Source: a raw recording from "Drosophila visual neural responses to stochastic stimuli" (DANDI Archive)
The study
The authors alter ion channel expression in single cell types of the fly motion-detection circuit and ask how the timing of excitatory and inhibitory inputs relates to the speed tuning of the direction-selective T4 and T5 cells. Mi1 is one of the excitatory inputs to T4.

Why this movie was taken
It is one of many recordings of visual responses in identified cell types; this one is a control (Mi1_GC6f, female, no manipulation listed), while others in the collection carry channel manipulations in Mi1. It was not chosen for what it shows and may be uneventful. Two-photon imaging (930 nm) of Mi1 in the optic lobe of a living fly; one greyscale panel of GCaMP6f, brighter as calcium rises. Excerpt of raw frames 3983-4762 of 11576, 4 averaged per frame, 195 frames, 0 to 59.69 s (about 0.31 s apart, assuming 13 Hz; the series header says 3 Hz, taken to be an error). Averaging hides faster changes. Visual stimuli were used in the session, but those during this clip are not stored. Light smoothing, fixed contrast, 2x enlargement; frames appear already motion-corrected, so black margins or jumps may occur. Stripes or uniform flicker are probably stray stimulus light. Scale not recorded; orientation may be rotated or mirrored; no structures are labelled.

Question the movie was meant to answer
How does calcium in unmanipulated Mi1 neurons vary over time during a visual stimulation session, and where in the field?

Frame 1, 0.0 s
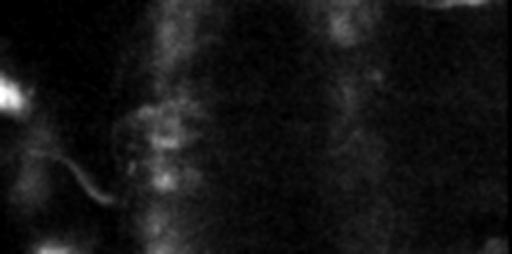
Mi1 neurons are columnar interneurons of the medulla, about one per visual column. From other work, each has its cell body in the outer cortex, a neurite crossing the layers, input arbors in M1 and M5 and an output arbor in M9-10. L1, a major input, releases glutamate, and brightening quiets it. GluClα is the likely receptor that turns this into excitation of Mi1, but GABA acting through Rdl is also needed, so the sign inversion is spread over several synapses [PMC6845231]. Mi1 then depolarises, admits calcium and releases acetylcholine onto T4 dendrites in M10. The timing of this excitation relative to inhibition helps set T4's speed tuning, and this unmanipulated control shows Mi1's normal calcium signals.

Here the Mi1 population holds an uneven calcium signal in two layered bands separated by a dim stretch, as expected of arbor layers joined by thin axons. The nearer band is brighter, with compact spots that are probably branches or boutons of individual columns. Intense bodies beside it, with a thin, curved process running toward the band, are probably somata and a cell-body fibre, which would make this the outer side and the band possibly M1; the farther band would then be M5. The layer identities remain guesses. One frame cannot separate higher calcium from more GCaMP6f or better focus, so brightness here is a starting level, not evidence of a response.

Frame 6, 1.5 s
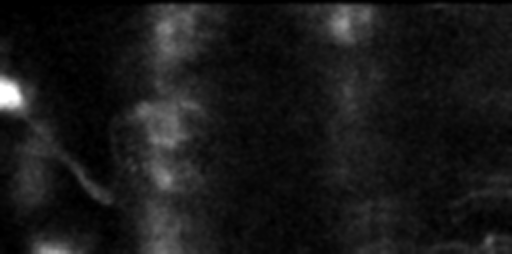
Calcium rises together in both Mi1 arbor layers over this interval. The broad, diffuse stretches at one end of the nearer and farther layers climb in step, each by about a third by 1.5 s, and the branches in the middle of the nearer layer rise by about 15%. Two layers far apart along the same axons brightening in proportion is what a drive shared across columns would produce, probably a visual one, although the stimulus is not recorded. The unlabelled-looking cortex gains far too little for stray light to explain it.

The living brain also shifts slightly through the focal plane, so fine shape changes too: the compact spot in the nearer layer softens, the neighbouring ring of branches looks filled in, and thin strands come into view beyond the farther layer. The bright soma brightens by nearly a fifth, which could be focus or somatic calcium.

The thin process, whose outer end first bent away beneath the bright soma, appears by 1.2-1.5 s as a straighter course leading up toward it. A neurite cannot plausibly grow or reroute that fast; refocusing is more likely. The join is faint, and two overlapping fibres remain possible.

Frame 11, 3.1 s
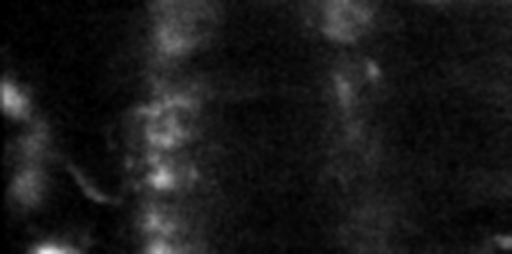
The shared calcium rise peaks in this interval: both Mi1 arbor layers are brightest near 2.2-2.5 s, about 40% above their level at the start in their broad stretches. They then dip by roughly a tenth as the brain shifts sharply in depth between 2.8 and 3.1 s, so falling calcium and lost focus cannot be separated in that last step.

That step itself is mainly movement. The bright soma dims abruptly, by about a third, and the thin fibre loses its outer end, while two compact spots stand out in the farther arbor layer and the nearer layer shows more separate clumps. A real fall in somatic calcium could contribute, but it would not also remove part of a neurite and reveal new structures elsewhere. The new spots are probably pieces of one or two columns' arbors coming into focus, although local calcium entry there cannot be excluded.

By 2.5 s the fibre again bends away beneath the bright soma, toward a dimmer, diffuse body. This weakens the earlier inference that it belongs to the bright soma: it may serve another cell, or two fibres may overlap.

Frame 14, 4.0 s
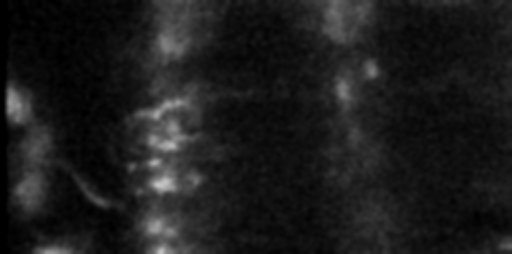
The Mi1 arbors stay in their raised calcium state while one group of columns comes into sharper view. The broad stretches of the two layers hold nearly level, still about 15-25% above where they began, so the shared signal is sustained rather than brief.

By 3.7-4.0 s, the diffuse ring in the nearer layer has resolved into a slanting branch with finer twigs and separate compact swellings below it. Since detail sharpens while the broad stretches hold steady and the bright soma reaches its dimmest, the brain has probably moved these columns into focus. Local calcium entry into the swellings could still add to their brightness.

A very faint, straight neurite now extends from this arbor across the dim stretch toward the farther layer. It fits the axon expected to carry a column's signal between layers, though its full course cannot be traced. The two spots in the farther layer persist, so they are real structures rather than one-frame noise, probably part of a column's second arbor.

The curved fibre's outer end returns faintly, leading toward the junction of two dim, soma-like bodies. This further weakens its assignment to the bright soma.

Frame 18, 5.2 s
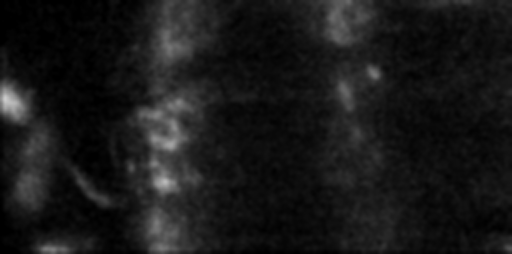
The raised calcium level persists in both Mi1 arbor layers to the end of this interval, about five seconds after it began to build, while the brain moves back toward an earlier focal depth. The broad stretches of the layers change by only a few percent, which suggests a maintained drive rather than a single transient.

In the nearer arbor layer, the slanting branch and separate swellings hold until about 4.6 s, then blur, and by 5.2 s a ring of branches like the earlier one has returned. Those columns were therefore in focus only briefly. The bright soma regains signal while the swellings soften and the farther spots persist, one now looking more like a short streak. Opposite changes fit refocusing better than a common drive, and more of the soma has also shifted into view. A slow somatic calcium rise could contribute.

At 4.3 s the curved fibre's inner end seems to turn up faintly toward the edge of the nearer layer, which supports its role as a cell-body fibre. By 5.2 s its outer end fades near the dim somata, so its parent cell remains uncertain.

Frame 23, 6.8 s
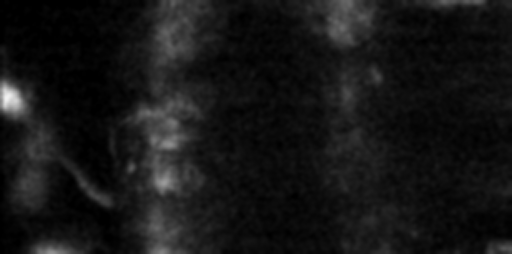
Calcium begins to fall in the Mi1 arbors, modestly and unevenly, as the tissue drifts slowly in depth. The nearer layer's broad stretch loses about 9%, the farther one only a few percent, and the column's ring about 14%. The first is probably the start of a shared decline; the larger losses also reflect one column's deeper parts leaving focus.

The two spots in the farther layer fade mostly between 5.5 and 6.2 s, and the faint axon crossing the dim stretch is lost over the same period. This joint loss hints that they belong to the same column. The bright soma becomes brighter and more compact meanwhile, so focus, not calcium alone, is at work there.

From 5.5 s, a thin neurite stands out, arching from the nearer arbor toward the cell bodies and bending down near a small spot. It may continue the curved cell-body fibre into this arbor, but a gap remains between them. The curved fibre's outer end alternates between the junction of the dim somata and a straighter course toward the bright soma, so its parent stays unresolved.

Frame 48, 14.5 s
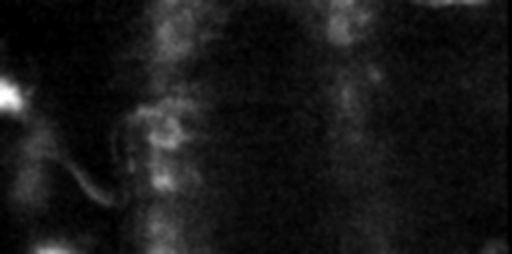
The Mi1 arbors go through a shared calcium trough and a second rise. Both layers sink together to a low at about 8-9.2 s, some 17-20% below their level at 6.8 s, then climb in step from 9.5 s, and by 11.7 s stand about 30% above the trough; they dip briefly near 12.6 s and are high again at 14.5 s. The column's ring follows, while the bright soma does not. The rise begins about 9-10 s after the first one, and it lifts widely separated arbors without redrawing them. That fits a drive common to many columns, probably the stimulus, better than refocusing.

From about 9 s, one column's branches in the nearer layer resolve into a clear ring around a dim centre and remain so, with a compact swelling beside it. The arching neurite also persists. The tissue has therefore probably stayed closer to one depth than in the first seconds, although a faint spot in the farther layer comes and goes.

The curved fibre mostly leads to the junction of the dim somata, further favouring a parent there. A faint spur at the bright soma's side, visible intermittently, might be that cell's own neurite. The curved fibre's inner end briefly seems to turn up toward the small spot at 8 s, weakly supporting a link with the arching neurite.

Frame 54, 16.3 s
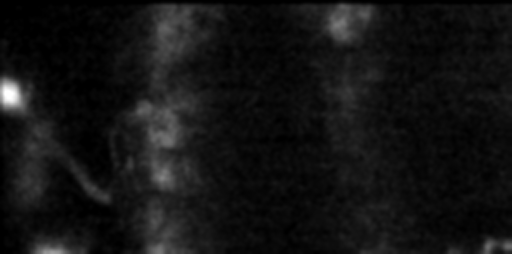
Calcium probably falls again in the Mi1 arbors as the brain also shifts a little. After about 15.1 s the broad stretches of both layers drop together by 15-20% within one 0.3 s step. The farther one then partly recovers while the nearer one stays about 14% down, so the fall is shared at first and uneven later.

Movement adds to it. In the nearer layer, the ring of branches softens into a dimmer patch and its neighbouring swelling weakens, each by more than most of the broad stretches, while the faint spot in the farther layer fades and a hollow outline sharpens at the field's edge beyond it. Loss of focus in this column and lower calcium both fit, and cannot be fully separated here.

The bright soma shrinks to a compact, rounded profile by 16.3 s, too quickly for a real change in cell size; a different slice through it is more likely. The arching neurite persists, but its gap from the curved fibre remains. That fibre's outer course straightens again, leaving its parent cell unresolved.

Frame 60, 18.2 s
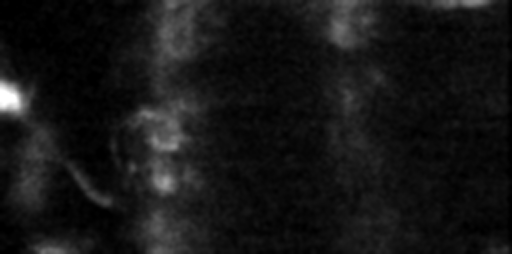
The Mi1 arbors hold a middling, roughly steady calcium level: the broad stretches of both layers vary by only about a tenth and end within a few percent of where they started. One column's arbor in the nearer layer meanwhile regains the definition it lost in the last interval. Its ring of branches is already clearer by 16.6 s and, despite some flicker, the swelling next to it tightens into a compact spot from 17.5 s. Because this gain is local, returning focus explains it better than a common visual drive, although calcium entry confined to this column could add to it.

In the last steps the tissue also slides slightly along the layers: the hollow outline and a soma-like body fade at one edge while a bright structure enters at the opposite edge. This newcomer should therefore not be read as a cell becoming active.

The spur beside the bright soma now recurs in most frames, supporting a real neurite there. The curved fibre's outer stretch approaches that soma faintly at 17.2 s, then is lost near the dim somata, so its parent remains unresolved.

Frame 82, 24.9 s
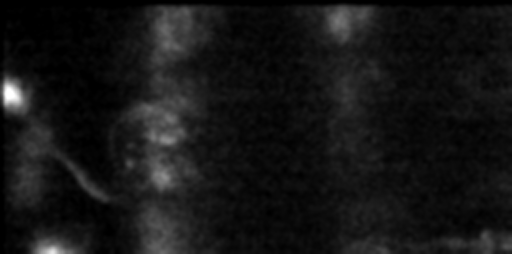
A third shared calcium rise occurs in the Mi1 arbors. Both layers dip to a low near 19.1-19.5 s and then jump together by roughly 35-40% between 19.4 and 20.0 s. With fluctuations, they stay raised to the end of the interval. This is again about 10 s after the previous rise, as a repeating stimulus would produce, and the bright soma shows no matching step. The low and raised states show the same ring and swelling, so the change is in brightness rather than in what is in focus.

Two faint spots in the farther layer are clearest at 20.3-21.5 s, just after the rise, so calcium entry may help reveal them. They weaken by 24.9 s, and the swelling softens, more likely from refocusing.

In the last step the tissue slides slightly along the layers: the structure at one edge leaves, while more of a soma and a thin strand appear at the opposite edge. These are not newly active cells, and the bright soma's narrower profile partly reflects loss at the field's margin.

The curved fibre now repeatedly meets the junction of the dim somata, strengthening the case for a parent there. The arching neurite bends down toward its inner end, most clearly at 20.3 s, as a single cell-body fibre entering this arbor would, but a gap remains.

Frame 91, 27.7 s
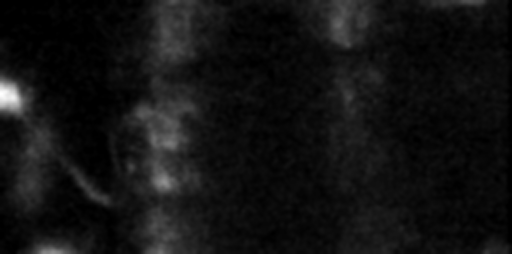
Calcium falls together in the two Mi1 arbor layers over this interval. Their broad stretches lose about 20-23% between 24.9 and 27.7 s, mostly by 25.8 s and again at 27.1 s, and the column's ring loses about 11%. The bright soma does not follow. The fall begins about 5 s after the last rise, so the arbors have probably spent about as long raised as one phase of a repeating stimulus lasts.

The column's ring of branches and compact swelling stay well defined around 26.5-27.1 s, while both layers are already dimming, so this is not simply lost focus. The ring then softens at 27.7 s as a faint streak in the farther layer becomes clearer, which does suggest a small depth change. The tissue also slides slightly: the bright soma is increasingly cut off, and a strand leaves one edge as another enters opposite.

The curved fibre's outer course varies: it bends to the junction of the dim somata when the arbor is sharp (25.2, 26.5-27.1 s), but straightens toward the bright soma when the arbor softens (25.8, 27.7 s). This tempers my last note's case for a dim parent: two cell-body fibres may overlap at slightly different depths. The arching neurite is clearest at 26.5-26.8 s, yet its gap from the curved fibre remains.

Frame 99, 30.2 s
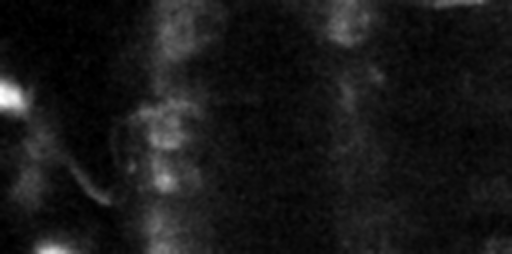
The Mi1 arbors sit in a shared calcium trough until about 29.5 s, then rise together. Within 0.6 s the broad stretches of both layers gain roughly 35%, and the ring gains about 13% overall, with no step in the bright soma. This is the fourth such rise, again about 10 s after the last, strengthening the case for a drive that repeats and is shared by many columns.

In the nearer layer, one column's ring of branches regains its dim centre by 28.6 s, keeps it through 29.2 s, then partly fills in by 30.2 s, while the neighbouring swelling stays compact. The filling coincides with the rise, so calcium may contribute along with slight movement in depth.

In the farther layer, a faint spot fades around 29 s and returns by 30.2 s, when the brightest patch also looks broader and rounder; both are part of the shared rise. A very faint neurite seems to leave the nearer arbor across the dim stretch at 28.6 and 30.2 s, when that spot is visible, weakly supporting an axon joining them.

The curved fibre straightens at 28.6 and 29.2 s although the ring is sharp, so my last note's link between its course and arbor focus does not hold. Its inner end may turn up faintly toward the arching neurite at 28.9 s.

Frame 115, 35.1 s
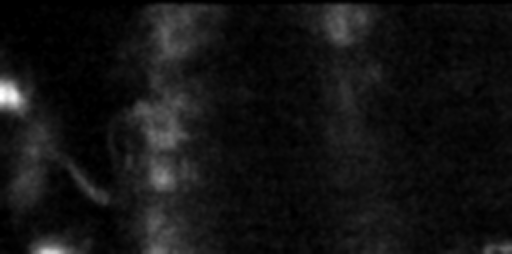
The Mi1 arbors keep their raised calcium level until about 33.5 s and then begin a shared fall. The broad stretches of both layers stay high, with some fluctuation, and drop by about 15% from 33.5 to 35.1 s, a little ahead of the movement that marks the last frame.

Through the raised phase one column keeps its ring of branches and compact swelling, while the two spots in the farther layer flicker, clearer at 31.1, 32.6 and 33.5 s.

By 35.1 s the brain has probably also just moved: the ring blurs, the small spot beside the arching neurite doubles into parallel streaks, and a strand leaves one edge while a structure enters at the opposite one. Averaging frames during movement would smear fine branches this way, whereas a fall in calcium would dim them without duplicating them. Both therefore seem to act here, the calcium fall across the layers and the smear in the fine detail.

The curved fibre bends to the junction of the dim somata at 31.1 and 33.5 s, but runs straighter toward the upper dim body at 34.2 s, so its parent remains unresolved. The arching neurite persists, still separated from it by a gap.

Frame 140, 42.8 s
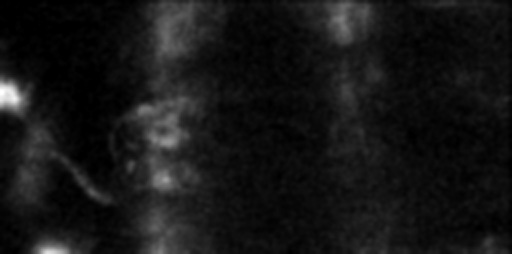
The Mi1 arbors pass through their deepest shared calcium trough so far and then a fifth rise. Both layers continue down to a low at about 38-39.4 s, some 20-25% below their level at 35.1 s, then climb together from 39.7 s, reaching about 55% above the trough by 42-43 s. The bright soma changes little. The rise starts about 10 s after the last, and climbs over two to three seconds rather than in one quick step.

The low is not a loss of focus: by 36.3 s the column's ring of branches has its dim centre back, the doubled streaks beside the arching neurite have merged into one compact spot, and these stay sharp while the layers dim. Two faint spots in the farther layer show through 36.3-38.8 s, with hints of a very faint neurite crossing the dim stretch toward them, again weakly consistent with an axon.

Around 41.5 s the brain slides along the layers again: the ring fills in, the spots fade and a structure enters at one edge, much as at 35.1 s. The ring is recovering by 42.8 s. Sideways and depth movement therefore probably occur together, as a repeated pull on the brain would produce.

The curved fibre meets the junction of the dim somata at 36.3 and 38.8 s but runs straighter at 41.5 s, so its parent stays unresolved. The spur beside the bright soma is clear at 42.8 s.

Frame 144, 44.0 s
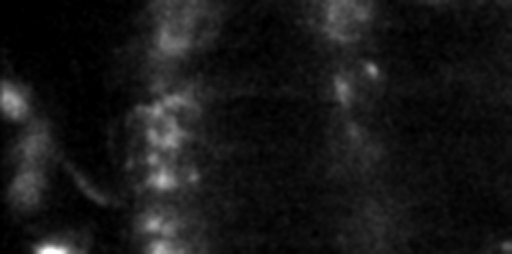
Calcium stays high in both Mi1 arbor layers, near the level reached in the last interval, while the brain shifts abruptly in depth, mainly between 43.7 and 44.0 s. The broad stretches change by only a few percent before that step, so the shared signal is being sustained.

In the step itself, two spots in the farther arbor layer sharpen into compact bodies, and the nearer layer breaks into separate swellings, while the arching neurite nearly vanishes. The bright soma, already fading from about 43.4 s, dims further as the two dim somata become more distinct. These opposite changes closely repeat those at 2.8-4.0 s, so the movement returns to a depth seen before, strengthening the refocusing reading for this step. Calcium entry into the spots could still add to their brightness.

A very faint, straight neurite again crosses the dim stretch from the nearer arbor toward the spots as they sharpen. Its reappearance with them supports an axon carrying one column's signal between layers, though its full course is not traced. The curved fibre weakens and its outer end fades before the dim somata, leaving its parent unresolved.

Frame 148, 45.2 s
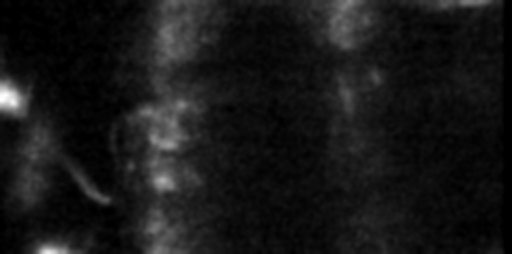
The Mi1 arbors keep their raised calcium level, about 5 s after it began to build, as the brain returns from the brief depth shift at 44.0 s. The broad stretches of both layers vary by only a few percent.

The bright soma recovers mostly between 44.3 and 44.6 s and its spur reappears, while the two spots in the farther layer fade, chiefly by 44.9 s. The separate swellings at the lower end of the nearer layer blur together, and the arching neurite comes back. The same reversal followed the earlier shift, so refocusing remains the best account of these local changes, although somatic calcium could also be rising.

At 44.6 s the very faint axon is clearest where it leaves the slanting branch of the nearer arbor, just as the spots are weakening. It probably runs obliquely through the plane, so different parts come into focus in turn. This strengthens its origin in that arbor, but not its link to either spot.

The curved fibre bends plainly to the junction of the dim somata at 44.9 s, then straightens toward the upper one by 45.2 s, leaving its parent unresolved.

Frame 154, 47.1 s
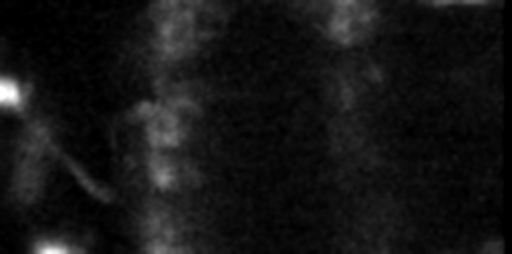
Calcium falls together in the Mi1 arbor layers. Between 45.2 and 47.1 s the broad stretches of the nearer and farther layers lose about 15% and 12%, and the column's ring about 19%, while the bright soma keeps its signal. The fall starts roughly 5-6 s after the last rise began, in keeping with the earlier cycles.

Small wavering in depth and position adds to it. The column's ring shows its dim centre best at 45.8-46.2 s, then softens by 47.1 s as its swelling dims, and a structure enters at one edge. In the farther layer the streak weakens from 45.8 s and the spot beside it flickers. Some of the loss in these fine outlines is therefore probably focus.

The curved fibre bends to the junction of the dim somata at 45.5 and 46.2 s, when the arching neurite is clear. It straightens at 45.8 and 47.1 s, when that neurite fades and a faint trace extends from the bright soma toward the upper dim body. Two overlapping fibres at different depths would explain this alternation, though the join to the bright soma is still too faint to settle the parent.

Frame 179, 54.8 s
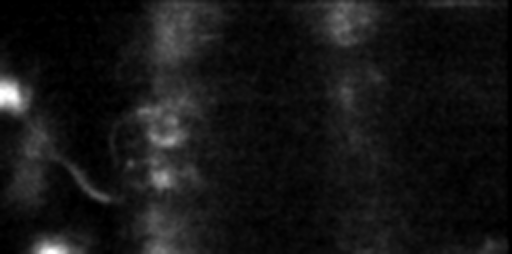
The Mi1 arbors complete their fall and rise a sixth time. Both layers sit low from 47.7 to 49.5 s, climb together from about 49.8 s and reach roughly 30% above the trough by 51.4 s, then stay raised, with fluctuation, to 54.8 s. The bright soma does not follow. The start is again about 10 s after the last rise.

The brain also settles back to a familiar depth. One column's ring of branches regains its dim centre by 49.5 s, before the rise, and largely keeps it through 54.8 s, beside a compact swelling; the arching neurite and its small spot sharpen too. The return of detail is therefore refocusing, while the brightening that follows is probably calcium. In the farther layer, a spot stands out at 51.1-52.3 s, near the peak of the shared rise, and then weakens.

The curved fibre mostly bends to the junction of the dim somata, running straighter at 52.3 s. At 54.8 s that bend coexists with a faint trace from the bright soma along the upper dim body, so the two courses do not strictly alternate, as my last note implied. This favours two overlapping neurites, although the parent remains unproven. The gap between the curved fibre and the arching neurite also remains.

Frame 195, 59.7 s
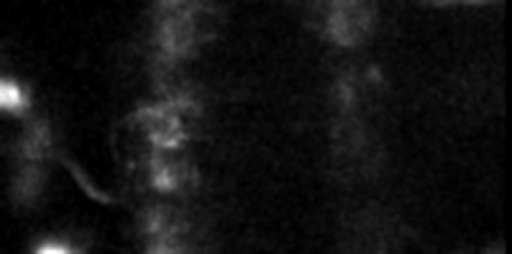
The Mi1 arbors end the clip in a shared calcium trough. Both layers fall by about 21-22% from 54.8 to 59.7 s, mostly by 57.2 s, and then stay low, with little matching change in the bright soma. As in earlier cycles, the fall follows about 5 s of raised signal.

Movement again alters the fine detail. One column's ring of branches fills in and blurs by 57.2 s, regains a bright lower edge by 58.2-58.8 s, and is irregular again at 59.7 s, while its neighbouring swelling persists. The small spot beside the arching neurite alternates between compact and stretched. In the farther layer, one spot becomes clearer from 58.2 s while its layer stays dim, so refocusing is likely, but local calcium entry is possible.

The curved fibre mostly leads toward the dim somata, then its outer end fades, leaving its parent and its gap from the arching neurite unresolved.

Over this minute the two arbor layers brightened and dimmed together six times, about every 10 s. The rhythm points to a common input that repeats, most likely the visual stimulus, but its timing is unknown. Responses confined to a few columns, or faster than the averaging, could still be hidden by movement.

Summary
Mi1 neurons carry brightness-increase signals through the medulla. From other work, brightening quiets L1; glutamate acting through GluClα and GABA acting through Rdl together turn this into excitation of Mi1 [PMC6845231], which admits calcium and releases acetylcholine onto T4. Here GCaMP6f outlines two probable arbor layers, with somata and fibres beside the nearer one.

The two arbor layers brightened and dimmed together about every 10 s. Rises began near 0, 9.5, 19.7, 29.8, 39.7 and 49.8 s, the signal stayed raised for roughly 4-6 s, and lows fell near 8-9, 19, 27-29.5, 37-39 and 48-49.5 s and at the end. One column's ring of branches and adjacent swelling kept the same form through highs and lows.

Brain movement was superimposed on this. At 2.8-4.0 s and again at 43.7-44.0 s, the bright soma dimmed while swellings and two spots in the farther layer sharpened, and both shifts reversed, the second by 44.9 s. Sideways slides accompanied blurring near 24.9, 35.1 and 41.5 s. A very faint neurite between the layers, probably an axon, was clearest at 3.7-4.0 and 44.0-44.6 s.

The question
The movie answers much of this. Over time, calcium in the arbors varies in a shared, roughly 10 s rhythm: single rises are about 30-55% from trough to peak in the broad, diffuse stretches of both layers, and the average difference between raised and low halves of the cycle is about 16%. It is smaller in the ring (about 8%) and swelling (about 4%). In space, the signal is strongest in the somata, moderate in the nearer layer and weaker in the farther one, but the rhythm belongs to the arbors: it is not detectable in the bright soma. The two layers change in step, and the change remains when the abrupt depth shifts are set aside. The surrounding cortex changes far too little for stray light to account for it, and the unchanged soma argues against laser power. A small contribution from movement in step with the rhythm cannot be ruled out.

Another recording from the same fly shows a similar 10 s rhythm, larger and unmistakable. The rhythm is therefore most likely a response to repeated stimulation, but the stimulus is not stored, so this is inferred. The abrupt changes at 2.8-4.0 and 44.0 s move in opposite directions in different places and point to refocusing.

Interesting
First, the rhythm is clear in the arbors but not in the soma. Synaptic input and calcium channels may be concentrated in the arbors, or slow, dense somatic signal may mask a small change. I am confident of the difference, not of its cause. Recording soma and arbor of one sparsely labelled cell during known flashes would test it.

Second, the nearer and farther layers rise together to within one 0.3 s frame. If they are M1 and M5, both are input arbors, and the output arbor in M9-10 is not identified here. Faster imaging of all three layers in one cell could show whether the signal is delayed or reshaped on its way to T4.

Third, the brain apparently revisits one depth at about 3-4 s and 44 s, each a few seconds into a raised phase. Muscle contraction, gut movement or a reaction of the fly to the stimulus could pull it. I am fairly confident of movement, but two events cannot show a link to the stimulus. Filming the fly while imaging a red structural marker would test this.

